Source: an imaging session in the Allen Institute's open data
# One grating, a ring of responses: the visual cortex of a running mouse appears to betray its gaze

A mouse saw the same drifting stripes 2,134 times in 27 minutes, and its visual cortex did not settle on one answer. A neuron would peak about 150 ms after the stripes appeared, keep that timing for a few seconds or even half a minute, then abruptly peak at 400 ms. Hundreds of other neurons changed at the same moment. Together their responses traced a closed ring, and the population rested at one place on it before jumping to another.

The likeliest cause is that the mouse kept moving its eyes. No eye measurements were available, so this is an inference from the neurons. If it is right, the eye supplied an unplanned experiment: it moved the image across the retina and revealed which parts of the cortex care exactly where a stripe falls. One depth of primary visual cortex cared most. The deeper cells, and the next visual area, kept steadier timing, though their responses still changed in size.

## The circuit and the experiment

Primary visual cortex (V1) receives the retinal image through the thalamus and passes it to higher areas, including the neighbouring lateromedial area (LM). Classical work distinguishes two kinds of cell along this route. A simple cell responds when light and dark stripes line up with particular parts of its receptive field, so it is sensitive to the pattern's position, or phase. A complex cell responds to the right orientation wherever the stripes fall, probably by pooling many simple cells.

This session, from the Allen Institute's OpenScope programme, followed 1,882 neurons for 73 minutes in one female mouse aged four and a half months. Of these, 1,046 lay in V1 and 836 in LM, at four depths in each area. They carried a fast calcium indicator concentrated in the cell body and were imaged about 11 times a second. The genetic label includes both excitatory and inhibitory neurons.

The mouse was head-fixed on a running disc and had no task. Gratings appeared for 0.37 s, separated by 0.33 s of grey. In the main block, 94% were the same "standard": nominally vertical stripes drifting sideways, always programmed to start in the same position. Four oddballs appeared 35 times each: a grating turned by 45°, one turned by 90°, a stationary grating, and a blank. Before and after came six-minute mixed blocks, in which 14 directions, the stationary grating and the blank were equally common. A later block varied the gaps between gratings.

This mouse ran for 98% of the first 39 minutes, averaging 25 cm/s. The main comparisons therefore all come from a running animal.

## 1. Responses to an unchanging stimulus lie on a ring

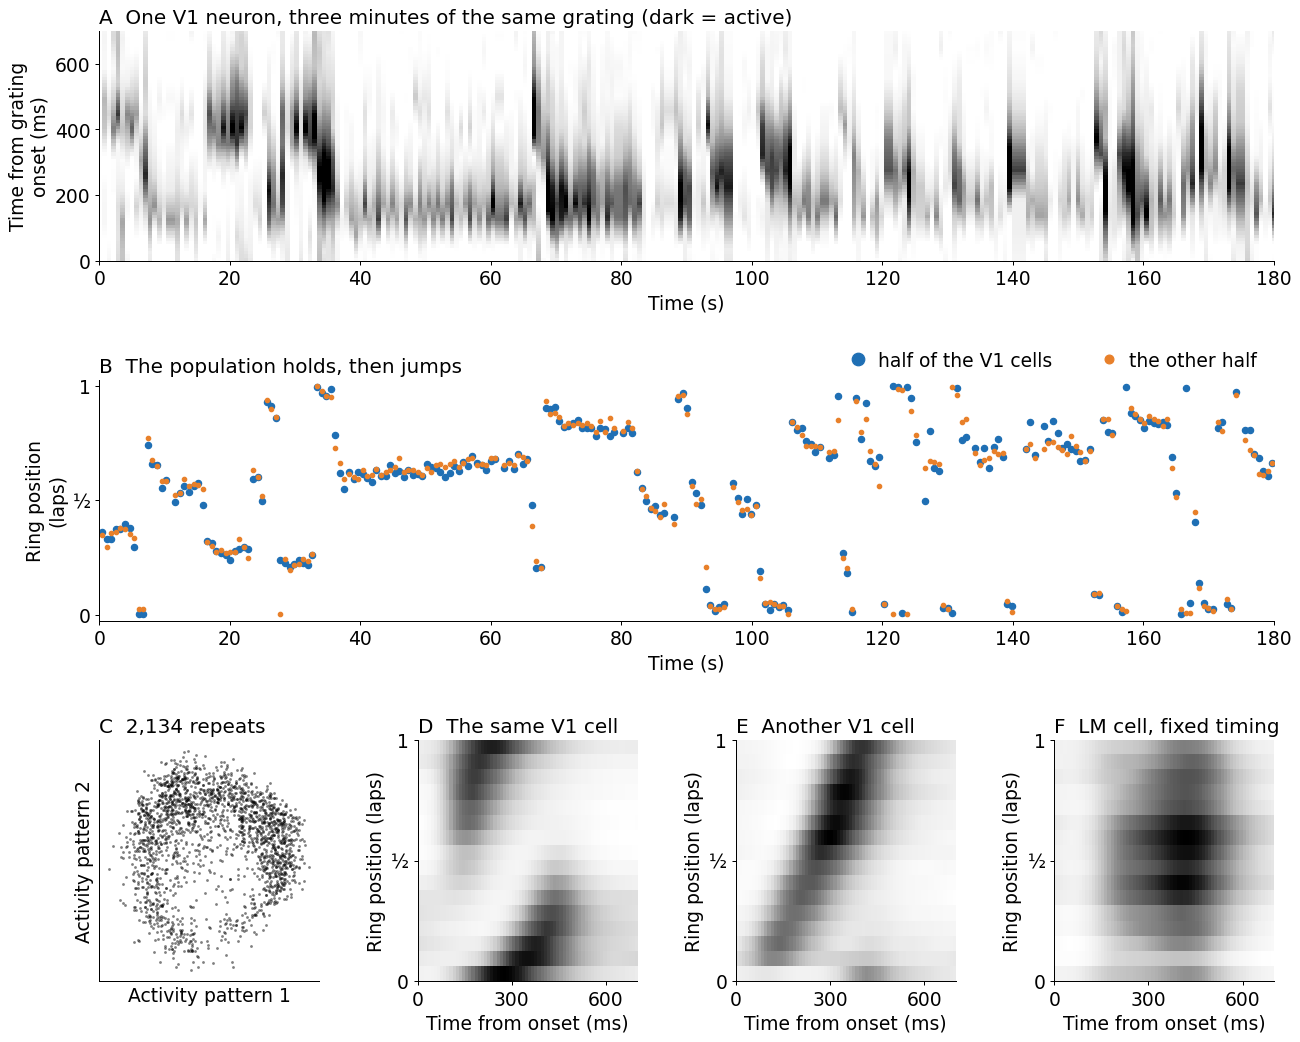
Panel A shows one V1 neuron switching between early and late responses. In panel C, each dot is the response of the whole V1 population to one standard, placed according to the two strongest patterns of trial-to-trial variation. Independent noise would give a filled cloud. These responses form a ring with a nearly empty centre.

Position on the ring reflects when cells fire. In the 32 most affected neurons, the peak response slid over a median range of 255 ms as the population went round (D and E). They all slid the same way: 255 of 257 steps between adjacent ring positions moved the peak later. A cell whose response slid off the end of the grating typically reappeared at its beginning.

The state was widely shared. Two separate halves of the V1 population agreed on each trial's position to a median of 2% of a lap (B). LM, taken alone, agreed with V1 to 6% of a lap, where unrelated signals would differ by 25%.

In 386 neurons, 21% of the total, the position indicated by other cells predicted more than 2% of the variation in the response's time course on held-out trials, beyond running speed and slow change. No neuron reached that level when the positions were shifted in time. Averaged over all cells the ring explained a modest 2.3% of this variation, against 0.6% for running speed. In the most affected cell it explained 57%.

A slipping clock would move every response together, but 106 of the steadiest cells, 42 of them in V1, kept their timing as a group to about 5 ms all round the ring (one is shown in F). The ring was also present in the uncorrected fluorescence, so the removal of background signal did not create it.

## 2. The ring behaves like sideways movement of the eye

The stripes repeated every 25° of visual angle and drifted at one cycle per 500 ms. If the eye turns a few degrees, each stripe reaches a simple cell's receptive field earlier or later. If it turns a full 25°, the original image returns. Eye position, seen through a repeating pattern, is therefore a circle. The timing shifts round one lap added up to about 400 ms, somewhat short of the 500 ms this account predicts.

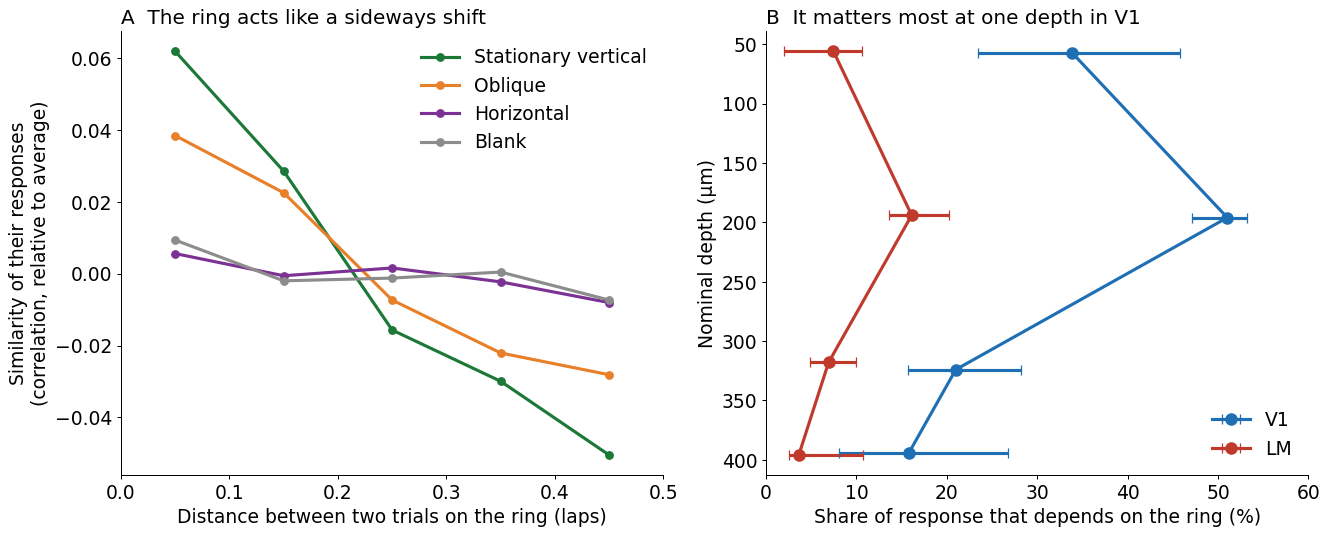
The oddballs provide a sharper test, because they played no part in defining the ring. A sideways shift should change which cells respond to stationary vertical stripes. It should also affect oblique stripes. It should do almost nothing to horizontal stripes, which merely slide along their own length.

The cells behaved in just this way (A). Two stationary gratings evoked more similar responses when the surrounding standards placed them close together on the ring. The correlation between closeness and similarity was 0.74. It was 0.68 for oblique gratings, but only 0.17 for horizontal gratings and 0.19 for blanks, with about 20 usable trials of each. A general change in arousal, or movement of the brain under the microscope, has no obvious reason to spare one orientation.

The dynamics also resemble fixations and saccades. From one grating to the next the population usually moved only 3% of a lap. But 315 times, or 12 times a minute, it jumped by more than a sixth of a lap. The median hold lasted 2.8 s and the longest 65 s. The median jump would correspond to at least 7.5° of gaze. Other work shows that head-fixed mice make rapid, mainly horizontal eye movements of 10–20° when they try to turn their heads (Meyer, O'Keefe and Poort, 2020).

Jumps were tied to the animal's behaviour, which argues against a display fault shifting the stripes. They occurred on 24% of trials when it ran at 10–20 cm/s, but on about 5% above 35 cm/s, and they came with larger changes of speed. In the grey gap just before a jump, V1 cells were 50% more active and LM cells 40%, as they might be if a saccade swept the screen's edges across the retina or brought its own motor signal. Oddballs did not provoke jumps: the position jumped across 27% of them, and across 25% of standards over the same two-step span.

One observation fits badly. Two thirds of the jumps went the same way, and the population wound through a net 46 laps, which no eye could do. My guess is that the eye made large movements one way and several smaller ones back; Meyer and colleagues found larger saccades towards the nose than away from it. Any movement between 12.5° and 25° would look like a smaller step in the opposite direction. Only eye tracking could confirm this.

## 3. Sensitivity to the ring peaks at one depth of V1

The repeatable time course of a cell's response has two parts: one that is the same everywhere on the ring, and one that depends on position. Panel B above gives the dependent share for the 648 cells whose activity clearly followed the standard, with 95% confidence intervals.

In V1 the median share was 34% at 57 µm, 51% at 196 µm, 21% at 324 µm and 16% at 394 µm. In LM, at matching depths, it was 7%, 16%, 7% and 4%. In half of these cells at 196 µm in V1, the time course was governed more by ring position than by the mere arrival of the grating. At 318 µm in LM, this was true of 1%. The peak and the difference between areas held among cells with similar signal strength, so poorer imaging is an unlikely explanation. They also held without the third of cells that the grating suppressed, though the deepest V1 plane then matched the uppermost.

Steady timing did not mean a steady response. At its least favourable ring position, the median deep LM cell was only half as active as at its best, after allowing for running and slow change. The median V1 cell at 196 µm was about a quarter as active.

This resembles the classical progression from simple cells in the input layer towards complex cells beyond it, although the tolerance here was partial. Pooling inputs with different preferred phases would produce it. The session does not show the connections, and slower responses or a larger proportion of broadly tuned inhibitory cells could contribute.

The layers cannot be named with confidence. The planes near 57 µm were already full of cell bodies, although layer 1 should hold few, so the stated depths probably run shallow. The most sensitive plane had the smallest and most numerous cells, with a median diameter of 13 µm against 15–16 µm in the other V1 planes. My guess is that it lay in or near layer 4, the main recipient of thalamic input.

## 4. Preferences hold, and the ring explains some drift in timing

Seventy-one percent of neurons distinguished among the grating directions. Of the 1,035 that did so in the first mixed block, 85% had the same preferred orientation, to within 22.5°, half an hour later. Chance would give 39%.

Yet the population's response to the standard changed noticeably. The cells' time courses in the first and last quarters of the main block correlated at 0.73, against about 0.96 for separate trials within one quarter. This could be read as plasticity caused by repetition. Over the same period, however, the population's favourite place on the ring moved by half a lap. Trials from matching ring positions correlated at 0.83, which removes a little under half of the change.

The ring did not explain drift in how strongly each cell fired. That pattern correlated at 0.89 between the two quarters, against 0.99 within one, and at 0.88 with ring position matched. The mouse had sped up from 21 to 28 cm/s, but matching its speed did not help either. This drift could reflect plasticity, arousal or the 3–10 µm shift in focus during the session.

A large jump could alter the response more than 20 minutes of repetition did. Small sets of trials from opposite sides of the ring in the same quarter correlated at 0.31. Sets from the same side, but opposite ends of the block, correlated at 0.55.

Between the two mixed blocks, after allowing for trial noise, responses to horizontal stripes correlated at 0.91 and responses to vertical stripes at 0.82. A sideways change of gaze predicts this difference, though so might long exposure to the vertical standard. Behavioural change is already known to masquerade as drift in mouse visual cortex (Sadeh and Clopath, 2022).

## 5. Activity is sparse, and cells are only weakly tied to their neighbours

The median neuron produced 0.6 large calcium transients a minute, each raising its fluorescence by about 80% and lasting about a quarter of a second at half height. The busiest tenth of the cells produced 45% of these events. They probably reflect bursts, and counting somewhat smaller events raises the rate to three a minute.

Neighbours had little in common. Direction tuning correlated at 0.03 for cells 15–60 µm apart and 0.02 for cells more than 240 µm apart, in line with the intermingled preferences usual in mouse cortex. Trial-to-trial fluctuations correlated at 0.028 between close V1 neighbours, 0.020 between distant V1 cells, and 0.016 between V1 and LM.

These small averages hide some strongly related pairs. Among the 386 ring-sensitive cells, 1,754 pairs (2%) had fluctuations correlated beyond 0.2 in either direction. Accounting for ring position left 480, while barely changing the average. Most of these pairs therefore need no direct connection to explain their coupling. They probably share an image that moves. A recent preprint reaches a similar conclusion in marmoset V1 with measured eye movements (Ressmeyer and colleagues, 2026).

## 6. A new orientation is amplified, but a stationary grating is not

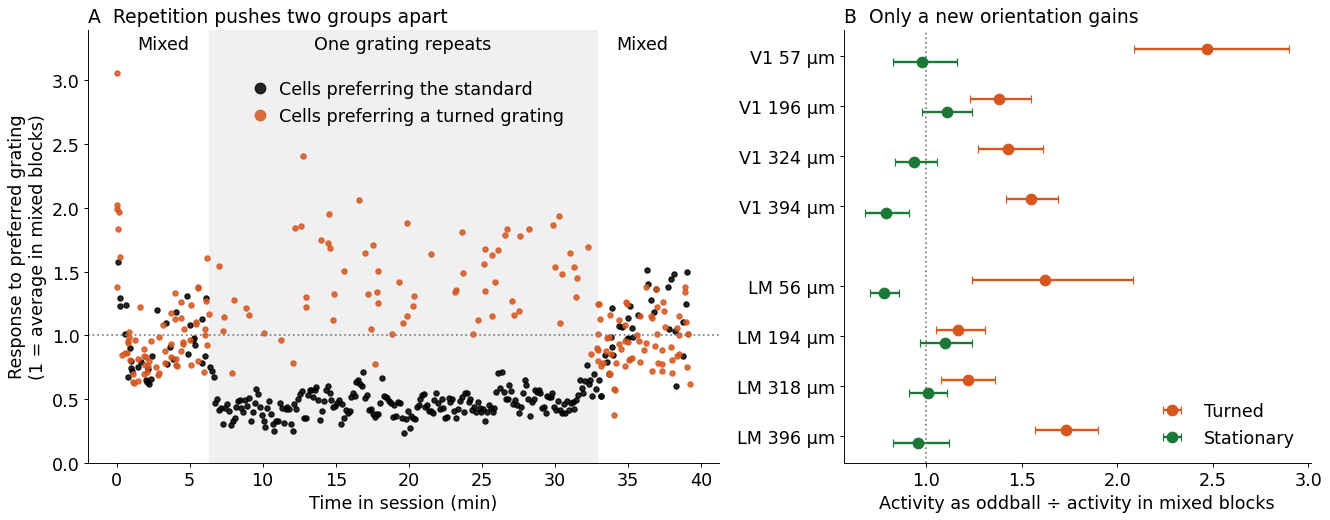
Repetition had the expected effects (A). The 118 cells that preferred the standard fell to 47% of their mixed-block response. They got there in about 40 s and declined no further over the next 26 minutes. They recovered within roughly a minute once the mixture returned.

Turned gratings evoked 1.41 times as much population activity when they were oddballs as in the mixed blocks (95% interval 1.26–1.58), at nearly the same average running speed. Activity here means firing estimated from the calcium signal. The gain was 1.26 against the first mixed block and 1.60 against the second, when the mouse ran more slowly. The stationary grating broke the pattern just as rarely, but its ratio was 1.02 (B), with about 80 cells gaining and 60 losing. Individual cells were selective too: 279 gained for at least one turned grating, 54 for both, and only five for all four oddballs.

The uppermost V1 cells stood out, with a 2.5-fold gain against 1.2- to 1.7-fold elsewhere. Electrical recordings have also placed such enhancement in the upper layers (Gallimore, Ricci and Hamm, 2023, preprint). But the activity added here was about the same at 57 µm as at 196 µm. The upper cells' ratio was large because they were only about a quarter as active during the mixed gratings.

Release from adaptation is the simplest mechanism. Each oddball was four times commoner in the mixed blocks, which should keep every orientation channel partly adapted, whereas the standard leaves the oblique and horizontal channels rested. Any such recovery must be quick, because oddball responses did not grow with the time since that oddball last appeared, typically 30 s (rank correlation 0.06). On the few trials available, the gain largely vanished within 10 s of the mixture returning.

A signal for broken expectation remains possible, and the stationary grating does not settle the matter. It shared the standard's orientation, yet kept its full population response while the standard's fell by 30%. It either escaped adaptation or had the loss made up by a contextual boost.

## 7. Most cells that respond to a missing grating respond to ordinary gaps too

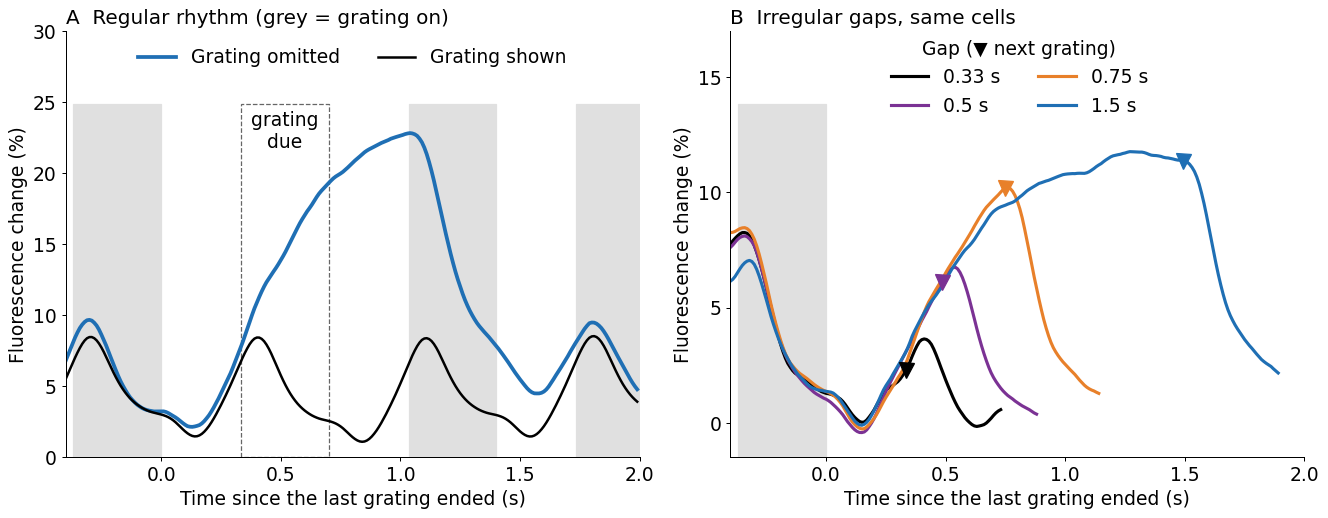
When a grating was omitted, 205 neurons (11%) became significantly more active than when it was shown. They were commonest near 320 µm, at 16% in V1 and 18% in LM, against about 5% at the top of V1.

Their average rise began before anything had gone missing, about 0.15 s after every grating ended. About six in ten were clearly climbing by the time the next was due. On ordinary trials the group's fluorescence rose from 1.5% to about 8% above baseline before the next grating cut it short (A). An omission let the same climb continue to about 22%.

With irregular gaps, the climb began at the same time and persisted until the next grating arrived, whenever that was (B). Of these cells, 71% rose significantly in the long irregular gaps, against 16% of other neurons. The probable mechanism is that gratings inhibit them and a grey screen releases them.

Context may still add something. The climb was only about half as large with irregular gaps, whether the mouse ran or stood still, although that block also came later. Gap-responsive cells identified separately responded 1.2 times as strongly to omissions among standards as to blanks in the mixed blocks. Most of the response, though, needs no expectation of a particular grating.

## What this mouse adds

The ring, its distribution across depths and its contribution to drift in timing are measurements from one animal, with one imaging plane per depth in each area. That gaze causes the ring is an inference, and that pooling makes LM more tolerant is a hypothesis drawn from earlier work. If both hold, the standard was constant only on the screen. The most position-sensitive V1 cells met a new version of it every few seconds, and even deep LM cells, which largely kept their timing, varied twofold in strength.

